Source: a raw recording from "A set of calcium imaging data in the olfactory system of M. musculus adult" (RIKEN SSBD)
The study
In vivo two-photon GCaMP imaging at several stages of the adult mouse olfactory system, comparing activity during nasal airflow (natural breathing, artificial sniffing or continuous flow) and during odors at several dilutions.

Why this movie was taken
It is the naris-open recording; a naris-occluded recording is also in the set. It shows mitral/tufted cell dendrites in olfactory bulb glomeruli of a living, anesthetized mouse, with GCaMP3 (brighter when calcium rises). Both panels show the same 481 x 40 µm strip, about 0.66 µm per displayed pixel. Top: gray fluorescence, fixed contrast, gamma 0.8, lightly smoothed. Bottom: dF/F, 4 µm blur; black no change, red +12%, yellow +32%, white +60% or more, blue -10%, cyan -20%. The reference is the mean of the whole movie, not a resting baseline, so blue means below average; detector offset is not subtracted, so percentages are approximate. 203 frames, 0.098 s apart, each the mean of 2 scans, cover 10.0 to 29.8 s of a 120 s recording. No odor is listed, breathing times are unknown, and motion and bleaching are uncorrected. The excerpt was not chosen for its content and may be uneventful.

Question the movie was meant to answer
With the naris open, does the calcium signal of these dendrites change over time, and if so where and with what timing?

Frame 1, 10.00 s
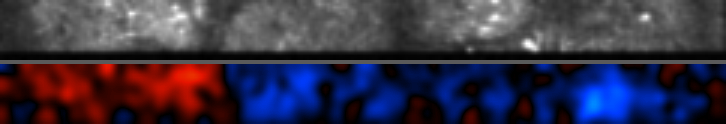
The mitral and tufted cells of this mouse's olfactory bulb send tufted apical dendrites into glomeruli, where sensory axons that mostly share one odorant receptor release glutamate onto them. The strip cuts through about four glomeruli in a row, each a bright mesh of GCaMP3-filled dendrite, separated by dim gaps that are probably periglomerular cell bodies and unlabelled neuropil. When the axons drive the tuft, calcium enters through NMDA receptors and voltage-gated channels, and periglomerular and short-axon cells restrain the response. Work elsewhere suggests that moving air alone can excite sensory neurons, partly through mechanosensation, and that anesthetized rodents breathe at 2-4 Hz [PMC7378796], so breathing through an open naris may pace some glomeruli without any added odor.

At this moment the glomeruli are not in the same state. The first one in the row averages about 6% above its movie mean, locally about 10%, and the rise stops at the gap before the second, as expected if each glomerulus has its own input. The second is about 5% below its average, and a patch in the fourth is lower still, by about 8%. "Below average" need not mean inhibited; these tufts may simply be between later rises. One frame cannot separate a breath-locked transient from slow drift.

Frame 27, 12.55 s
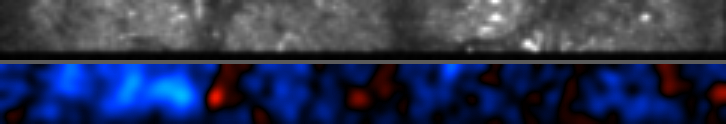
The first glomerulus in the row has lost its raised calcium, but in steps rather than one decay. Its tuft, about 6% above average at the start, is near average by 10.4-10.5 s, briefly raised again at 10.69 s, and by 11.18 s the half facing the second is about 11% low. Another rise near 12.06 s gives way to a low of about 7-12% by 12.55 s. Bursts of axonal glutamate could refill the dendrites between lapses in which calcium is pumped out, perhaps with periglomerular inhibition. GCaMP3 signals in beating heart cells decay in about 0.2 s [PMC4630588], so falls over 0.3-0.5 s are within its reach, and the repeated refilling argues against slow drift alone.

The other glomeruli did not follow. The near part of the fourth flashes to about 9% above average at 10.49 s, its far end brightens briefly near 10.88 s, and the second stays mostly at or below average. That mismatch favors separate inputs over whole-field motion. No breathing rhythm is obvious yet.

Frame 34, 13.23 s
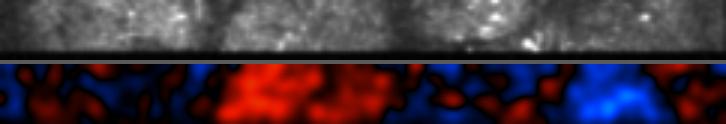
The second glomerulus now carries raised signal through nearly all its dendritic tuft, ending at the gaps on either side. It averaged about 4-8% below its mean at 12.74 to 12.94 s. Its half nearest the first glomerulus rose by 13.14 s, and the far half followed by 13.23 s, reaching about 10% and 5% above average. Axonal glutamate release could drive so fast a calcium rise, and the two halves need not receive it at the same moment.

The activity is staggered along the row. The far end of the fourth glomerulus rose at 12.65 s, the first brightened modestly near 13.04 s and was back to average by 13.23 s, and a low phase appeared in the first, then in the second, then in the fourth. Inputs with different delays could produce this, and so could tissue movement sampled along the scan. The whole row shifts sideways by only about 0.1 µm, 0.3 µm at most, so any such movement would have to be mainly in depth, which the strip cannot show directly.

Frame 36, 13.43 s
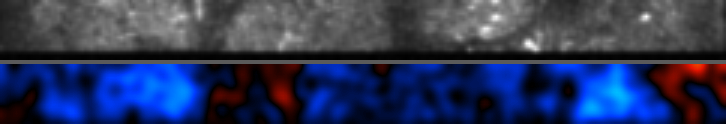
The second glomerulus loses its raised signal almost as quickly as it gained it. Its near half falls from about 10% to average in 0.2 s, while the far half goes from about 5% above to 4% below average by 13.43 s. The far half rose last yet faded first, which a simple wave crossing the tuft would not predict, and which would follow if its excitation were briefer than that of its neighbour.

The first glomerulus falls too, beginning in the half facing the second, which reaches about 11% below average; the outer half is about 5% low. The third dips slightly, and the fourth's near part reaches about 12% below average beside a slightly raised far edge.

GCaMP3 signals decay in about 0.2 s in beating heart cells [PMC4630588], so lapsing glutamate and calcium extrusion could account for much of these small falls. Bright dendritic landmarks barely shift sideways; a small movement in depth could add to the falls but is not shown.

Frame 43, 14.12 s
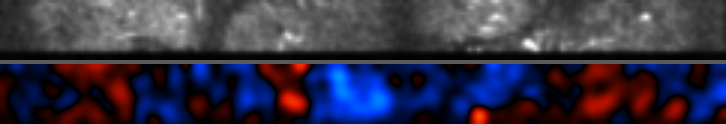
The first glomerulus's tuft recovers from its low phase, while the fourth's near part swings from low to high. The first stays about 11% below average beside the second until 13.63 s, is near average by 13.92 s, and its outer half is back at average by 14.12 s. A renewed trickle of axonal glutamate could drive a refill this gradual.

The fourth's near part, about 9% low at 13.83 s, reaches about 6% above average by 14.02 s. Fine processes become visible there as the signal climbs, as expected if individual dendrites load with calcium; a shift in depth could look similar.

The far half of the second stays low, ending about 8% below average and 13% in places, while a bright dendritic cluster at mid-tuft is raised by about 9%. The two halves are evidently not driven alike, and the far half may be a separate glomerulus. The first's lows, near 12.55-12.8 and 13.5 s, are just under 1 s apart, too slow for single breaths if this mouse breathes at the 2-4 Hz usual under anesthesia [PMC7378796], and two lows do not make a rhythm.

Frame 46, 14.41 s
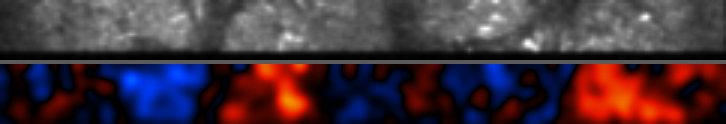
The second glomerulus and the near part of the fourth gain signal while the half of the first facing the second loses it. In the second, a mid-tuft dendritic cluster was already raised. By 14.41 s the elevation has spread around it through much of the near half, averaging about 9% with the cluster near 17%. The far half only climbs from about 8% below average to near average by 14.31 s and stays there. This supports two separately driven compartments, perhaps two glomeruli.

The fourth's near part pulses twice, about 6% up at 14.02 s, average at 14.22 s, and about 12% up at 14.41 s. Pulses roughly 0.4 s apart are near the breathing interval expected under anesthesia, so new axonal glutamate with each breath could drive them. A compact bright spot inside the same territory hardly changes as the dendrites around it brighten, which makes a simple focus shift less likely.

The first is now about 6-10% low beside the second, a third low roughly 0.9 s after the last. That cycle is too slow to be single breaths at 2-4 Hz; its source is open.

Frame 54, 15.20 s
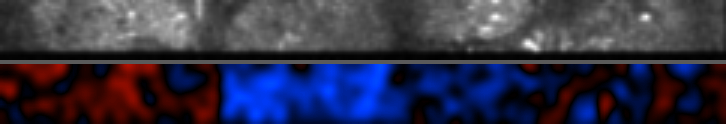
The second glomerulus loses its raised calcium and ends low across its whole tuft. Its near half is still elevated at 14.51 s, only the mid-tuft dendritic cluster and a small patch nearby stay clearly raised at 14.70 s, and by 15.20 s both halves are roughly 7-8% below average. A fall spread over about 0.7 s is comfortably slow enough for GCaMP3, so lapsing axonal glutamate and calcium extrusion could explain it, perhaps with periglomerular inhibition.

The first glomerulus moves oppositely, from slightly low at 14.80 s to weakly raised, about 2%, through most of its tuft by 15.20 s. The contrast is sharp at the gap between them, favoring glomerulus-specific input, although uneven tissue movement could mimic it.

The fourth's near part drops from about 12% above average at 14.41 s to about 4% low in roughly 0.4 s, then returns near average by 15.10 s. Brief input followed by extrusion could do this. The second's halves share this low phase although only the near half was raised before it, so whether they are one glomerulus or two stays open.

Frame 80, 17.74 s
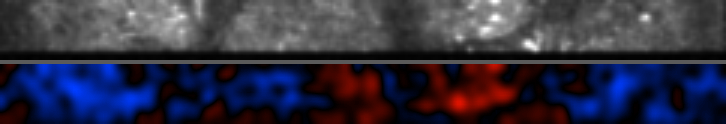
The second glomerulus makes its strongest rise so far, and raised signal then appears farther along the row. Its near half averages 11-13% above its mean at 15.79-15.89 s, the fourth's near part flashes with it at 15.79 s, and the third follows, about 9% up at 16.08 s with the second's far half and the gap between them. By 16.57 s the second is 6-9% low while the first is raised by about 8%. Receptor-specific inputs with their own timing would give such turns; signal in the gap is probably out-of-focus dendrite, though movement could add to it.

The second's far half adds a faster beat. Its peaks at 16.08, 16.77, 17.16 and 17.46 s fit a cycle of about 0.35 s, or 2.8 Hz, within the 2-4 Hz at which anesthetized rodents breathe [PMC7378796]. In a naris-occluded recording of the same row the tissue still shifts sideways at about 2.7 Hz, yet this half lacks a clear beat. Airflow-driven input therefore explains it better than movement. Slower swings persist when the naris is blocked, so they need not follow airflow.

By 17.74 s the first is 3-6% low and the third only weakly raised.

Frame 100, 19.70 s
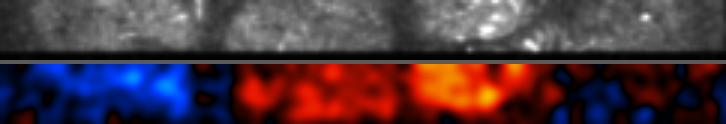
The fourth and then the third glomerulus make the largest rises so far. The fourth, 7-9% low through 18.72 s, brightens with its far edge at 18.93 s, dips, and reaches about 20% above average in its near part at 19.22-19.32 s. Two peaks about 0.35 s apart suit breath-paced glutamate release. The third, slightly low at 19.02 s, climbs first beside the second glomerulus, and averages about 17%, locally 23%, by 19.70 s. A build-up over about 0.6 s suits GCaMP3 summing several bursts of axonal glutamate, and the signal is weaker in the gap before the second. The bright dendritic cluster changes shape a little as it brightens, which uneven activity among dendrites or a small depth shift could produce.

The other tufts keep separate timing. The first is about 6-10% above average by 18.04 s, fades by 18.72 s, and ends 5-9% low. The second's far half peaks at 18.14-18.24 s and near 18.93 s, then reverses from low to about 12% above average at 19.61 s, times that keep the roughly 0.35 s beat. The slow rises share no common rhythm.

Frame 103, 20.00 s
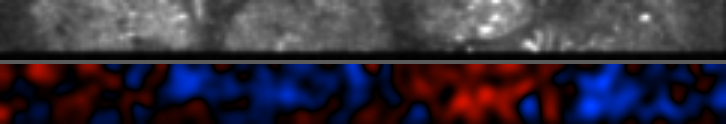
The third glomerulus loses most of its large rise but keeps some elevation. Its tuft falls in steps from about 17% above average to about 4% by 20.00 s, with the bright mid-tuft dendrites among the last to fade. If its axonal glutamate release has lapsed, calcium extrusion could produce this staged decline, because a fall over 0.3 s is within reach of GCaMP3, whose signals decay in about 0.2 s in beating heart cells [PMC4630588].

The second glomerulus, raised by 6-9% across its tuft at 19.70 s, is near average one frame later and slightly low in its near half by 20.00 s. The change is small, and in the far half it is timed like the falling phase of the breath-rate beat, so a lapse in airflow-driven input could account for part of it; depth movement remains possible.

The first stays low through 19.90 s, then its outer half returns to slightly above average while the side facing the second is still patchily low. The low phase thus appears first in one glomerulus and then in its neighbour, as near 13.2 s. The fourth's near part ends about 5% low.

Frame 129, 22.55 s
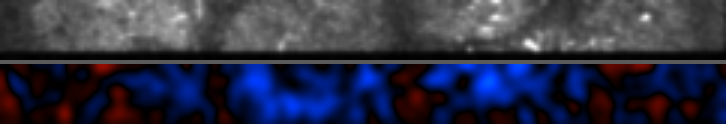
The near part of the fourth glomerulus makes its largest swing yet, from about 7% below average at 20.20 s to 21% above, locally 28%, by 20.39 s, while the third's tuft is also raised. A burst of axonal glutamate could lift dendritic calcium that fast, and the fall to about 5% low by 20.88 s takes 0.5 s, which GCaMP3 can follow. A compact bright spot within the same territory changes less than a quarter as much, so a focus shift explains the swing poorly. Fine processes that sharpen with it are probably the active dendrites. The territory goes 9% low at 21.27 s and is clearly raised again at 21.77-21.87 s.

All four glomeruli are at or below average at 21.27 s. A shared lull in input could do this, as could movement of the whole field. The first then makes its strongest rise so far, 12-14% across its tuft at 22.26 s and stopping at the gap before the second, and is near average 0.3 s later. A burst of input confined to one glomerulus fits this well. The second is low through most of this lull and ends low, as does the third.

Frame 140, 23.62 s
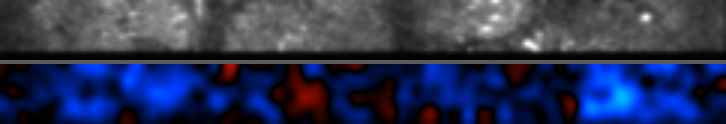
The second glomerulus fires a clear brief signal. Its far half is still about 7% below average at 23.23 s, yet by 23.43 s both halves average about 6-7% above it, with the mid-tuft cluster near 12% and the rise largely ending at the flanking gaps. Synchronous axonal glutamate release onto the whole tuft could lift dendritic calcium this abruptly. By 23.62 s only patches of modest elevation remain. A fall this small in 0.2 s is within what GCaMP3 can follow, and the far half's share of it has the timing of the breath-rate beat. Before the pulse the far half was low while the near half stayed closer to average, but the two then rose together, so whether they are separate glomeruli remains open.

The fourth's near part behaves differently, sinking from about average at 22.74 s to roughly 10% low by 23.43 s and staying there. A decline this gradual fits lapsing input and calcium extrusion, perhaps with periglomerular inhibition, though slow drift in depth could mimic it. The first rises weakly by 23.23 s, then ends about 5-7% low.

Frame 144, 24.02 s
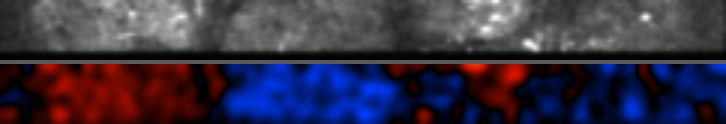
The first glomerulus regains signal while the second loses it. In the first, the tuft is about 6% low at 23.62 s. Its outer part leads, about 6% up by 23.83 s, the half facing the second catches up within about 0.1 s, and most of the tuft is raised by 5-7% at 23.92 s, still so at 24.02 s. Axonal glutamate could drive this rise; a lag this short across one tuft does not rule out input from one receptor type, and the sharp contrast at the gap favors an input separate from the second's.

The second's near half dips first and its far half follows between 23.83 and 23.93 s, so both end about 6% low. The far half's drop follows its last beat by the usual interval, so lapsing input with the breath is a fair reading. The low phase again appears in the second after the first, as near 13.2 and 20.0 s, but a few such sequences do not establish a wave along the row.

The fourth's near part jumps from about 9% low to about average between 23.73 and 23.83 s, then holds. This could be renewed input or a depth shift. The third's bright dendrites stay modestly raised.

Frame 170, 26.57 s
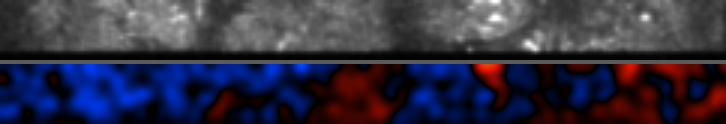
The near part of the fourth glomerulus fires a series of separate pulses. With its far part it rises to about 16% above average at 24.22 s, fades by 24.5 s, reaches about 15% at 25.30 s, is back to average at 25.50 s, and is 13-14% up again at 25.60-25.70 s before falling about 4% low by 26.19 s. The pair near 25.3 and 25.65 s is spaced by one breath at the 2.8 Hz beat, so glutamate released with each breath is a good explanation, and the compact bright spot inside the territory stays almost constant, against a focus shift.

The second glomerulus rises between and with those pulses. Its mid-tuft dendritic cluster leads at 25.30 s, the near half is up by about 11% at 25.50 s, and the far half joins one frame later, at 25.60 s, so the whole tuft averages about 13%. It is 3-4% low by 26.19 s, but the far half alone pulses again at 26.28-26.38 s. The near half's broader rise and the far half's brief, later pulses suggest different drive to the two. The first loses its raised signal by 24.41 s, recovers weakly, and is about 6% low near 26.4 s.

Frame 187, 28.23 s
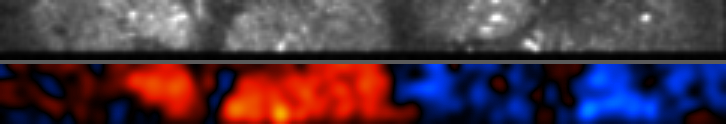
The second glomerulus makes its strongest whole-tuft rise so far, and its far half leads. At 27.94 s both halves and much of the first are about 4-6% below average. By 28.04 s the far half alone is about 12% up with a sharp edge inside the tuft, and only at 28.23 s is the near half raised to about 11%, with the mid-tuft cluster near 13%. Glutamate reaching the far half first, then the rest, could do this, and it supports two compartments that share slow drive but not the same fast input. The half of the first facing the second also climbs, to about 10%, while the gap between them hardly changes, as expected for signal in the dendrites, although uncorrected offset mutes percentages in dim tissue.

Earlier, at 26.68 s, the far half and the fourth's near part flash together, about 12% and 17% up, while the near half stays slightly low. Both then fade by 26.9 s and rise weakly near 27.4 s. Shared timing at separate glomeruli, close to the breath-rate beat, suggests common airflow drive. The fourth ends about 9% low and the third never rises clearly, so the late strong rise is local.

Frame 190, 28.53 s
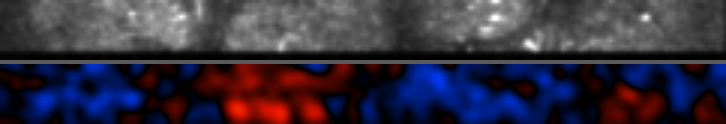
The second glomerulus gives up its strong rise from one side first. Its whole tuft peaks near 28.33 s, averaging about 12-15% above its mean, and is still about 10% up at 28.43 s. By 28.53 s the far half is near average while the near half keeps about 5%. Lapsing axonal glutamate and calcium extrusion could produce this, since GCaMP3 signals decay in about 0.2 s in beating heart cells [PMC4630588]. The far half both led the rise and led the fall, as a compartment with briefer input would.

The half of the first facing the second holds about 9-10% through 28.33 s, then drops to average in one frame. That is abrupt, so a small depth shift may contribute there, though a lapse in input is not excluded. The fourth's near part recovers from low to about average by 28.43 s.

The second's far half also faded first at 13.43 s, which keeps the two-compartment reading alive, but the long shared elevation shows the halves are not independent.

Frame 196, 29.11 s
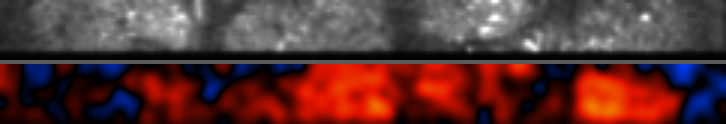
The far half of the second glomerulus and the near part of the fourth pulse twice, nearly together. The second's far half is about 5% low at 28.62 s, 8-10% up at 28.72-28.82 s, average at 28.92-29.02 s, and about 13% up again at 29.11 s. The fourth's near part reaches about 9% at 28.82 s and 12% at 29.11 s, with a partial fall between. A spacing of about 0.3-0.4 s matches the 2.8 Hz beat of this far half. In the naris-occluded recording of this row, neither territory shows a clear beat although the tissue still shifts sideways at about 2.7 Hz. Glutamate driven by airflow with each breath is therefore the best reading, with a contribution from movement still possible. The first pulse also reaches the third glomerulus.

The half of the first facing the second does the opposite, climbing to about 10% at 29.02 s while those two are near average, then weakening. It follows the same beat about half a cycle out of step, so its input may arrive in the other part of the breath, or inhibition may lag it; without a breathing trace the phases cannot be assigned to inhalation or exhalation.

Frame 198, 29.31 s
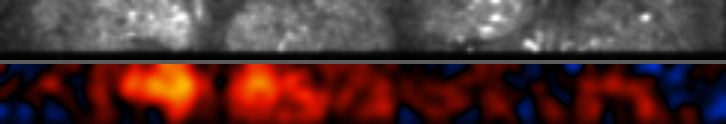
The facing parts of the first and second glomeruli now gain signal together as tissue farther along the row loses it. In the first, the half beside the second climbs from about 3% to 8% at 29.21 s and 16%, locally 24%, at 29.31 s. The second's near half goes from 4% to about 11-12%. Axonal glutamate could load dendrites this fast, and the gap between the two rises far less, as dendritic calcium would predict, though offset mutes dim tissue.

The second's far half is still raised at 29.21 s, so its whole tuft is briefly up, but 0.1 s later it retains about 5%. The fourth's near part falls similarly, from about 11% to 4%. These two drop at the expected trough of their shared breath-rate beat, just when the first's inner half peaks, half a cycle later. The alternation looks more like two groups of inputs active at opposite phases of the breath than like tissue tilting, which would not be expected to vanish when the naris alone is blocked. The near half of the second, which hardly carries the beat, is probably riding a slower rise.

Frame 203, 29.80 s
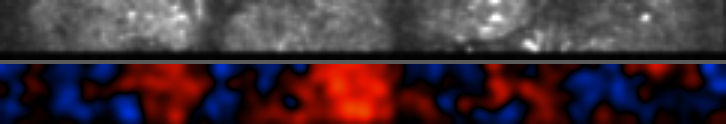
The far half of the second glomerulus keeps pulsing while the first loses signal more slowly. After its brief dip, that far half regains signal by 29.41 s, and at 29.51 s the whole tuft averages about 12% up, ending at the flanking gaps. The far half is about 2% up at 29.70 s, then alone returns to about 10% at 29.80 s. With the earlier peaks near 28.8 and 29.1 s, its rises come about every 0.35 s, or 2.8 Hz, inside the 2-4 Hz range of breathing under anesthesia [PMC7378796]. Airflow-driven glutamate release explains this best, because the naris-occluded recording of the same row has no clear beat there although tissue movement near that rate continues. That loss also argues against undersampled heartbeats, which occlusion should not stop.

The first's half facing the second fades unevenly from about 16% to 4% over 0.5 s, slow enough for lapsing input and calcium extrusion. The fourth's near part sinks to about 7% low, then largely recovers in one frame, again close to the beat. One pair of recordings and no breathing trace leave the link to each breath inferred.

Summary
Mitral and tufted cells extend apical dendrites into glomeruli, where sensory axons release glutamate, which raises dendritic calcium and thus GCaMP3 signal, while local interneurons restrain it. Moving air alone can excite sensory neurons, partly by mechanosensation [PMC7378796]. Here about four glomeruli changed on two time scales. Slow, local rises lasting a few tenths of a second came and went without a shared order: the first near 22.26 s, the second near 15.9, 25.6 and 28.3 s, the third at 19.6-19.8 s (about 17%), and the fourth near 19.3 and 20.4 s (about 20%). A faster beat of about 2.8 Hz ran through the movie, strongest in the second's far half and the fourth's near part, about 16% peak to peak on average. In the naris-occluded recording of the same row, slow rises persist but the beat falls to noise level (3-4%), although the tissue still shifts sideways near 2.7 Hz. The beat is therefore probably airflow-driven dendritic calcium, and the slow rises need no airflow through this naris. GCaMP3 decay of about 0.2 s in heart cells [PMC4630588] makes most of the quick falls plausible; depth movement may add to some.

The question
Yes. With the naris open the GCaMP3 signal changes over time, differently in each place. The second's far half and the fourth's near part pulse about every 0.35 s, nearly in step; the third carries a weaker version (about 7%), and the half of the first facing the second a beat of about 8% roughly half a cycle out of step. The second's near half and the first's outer half beat only weakly, about 5%. Slower rises of 10-20% are superimposed, each mostly confined to one or two glomeruli and without a steady rhythm. The rate lies in the 2-4 Hz range of breathing under anesthesia, and loss of the beat under occlusion points to airflow. One recording of each condition, no breathing trace and no depth-motion correction leave the link to individual breaths inferred, and some of the signal could still be movement.

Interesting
1. The second glomerulus's far half beats at 2.8 Hz while its near half barely does, with a sharp edge inside the tuft, as when the far half rose alone at 28.05 s. Yet the halves share slow rises, more tightly when the naris is occluded (correlation 0.87, against 0.59 open). They could be two adjoining glomeruli with common slow drive, or one with uneven input. Confidence is high in the pattern, low in its cause. A z-stack and receptor-tagged axons would test this.

2. The first's half facing the second beats about half a cycle away from the second's far half and the fourth. Different inputs may respond to different parts of the breath, or inhibition may delay one of them. Confidence is moderate. A breathing trace and artificial sniffing at several rates would test it, with a calcium-insensitive second fluorophore to exclude movement.

3. Slow rises through a whole tuft are about as large with the naris blocked. They could arise within the bulb: blocking the olfactory nerve in rats left spontaneous bulb firing unchanged, and external tufted cells burst on their own in slices [PMC3166066]. Ongoing firing of sensory neurons is the alternative. Confidence is moderate that airflow through this naris is not needed. Silencing the nerve or blocking glutamate receptors during imaging would separate these.

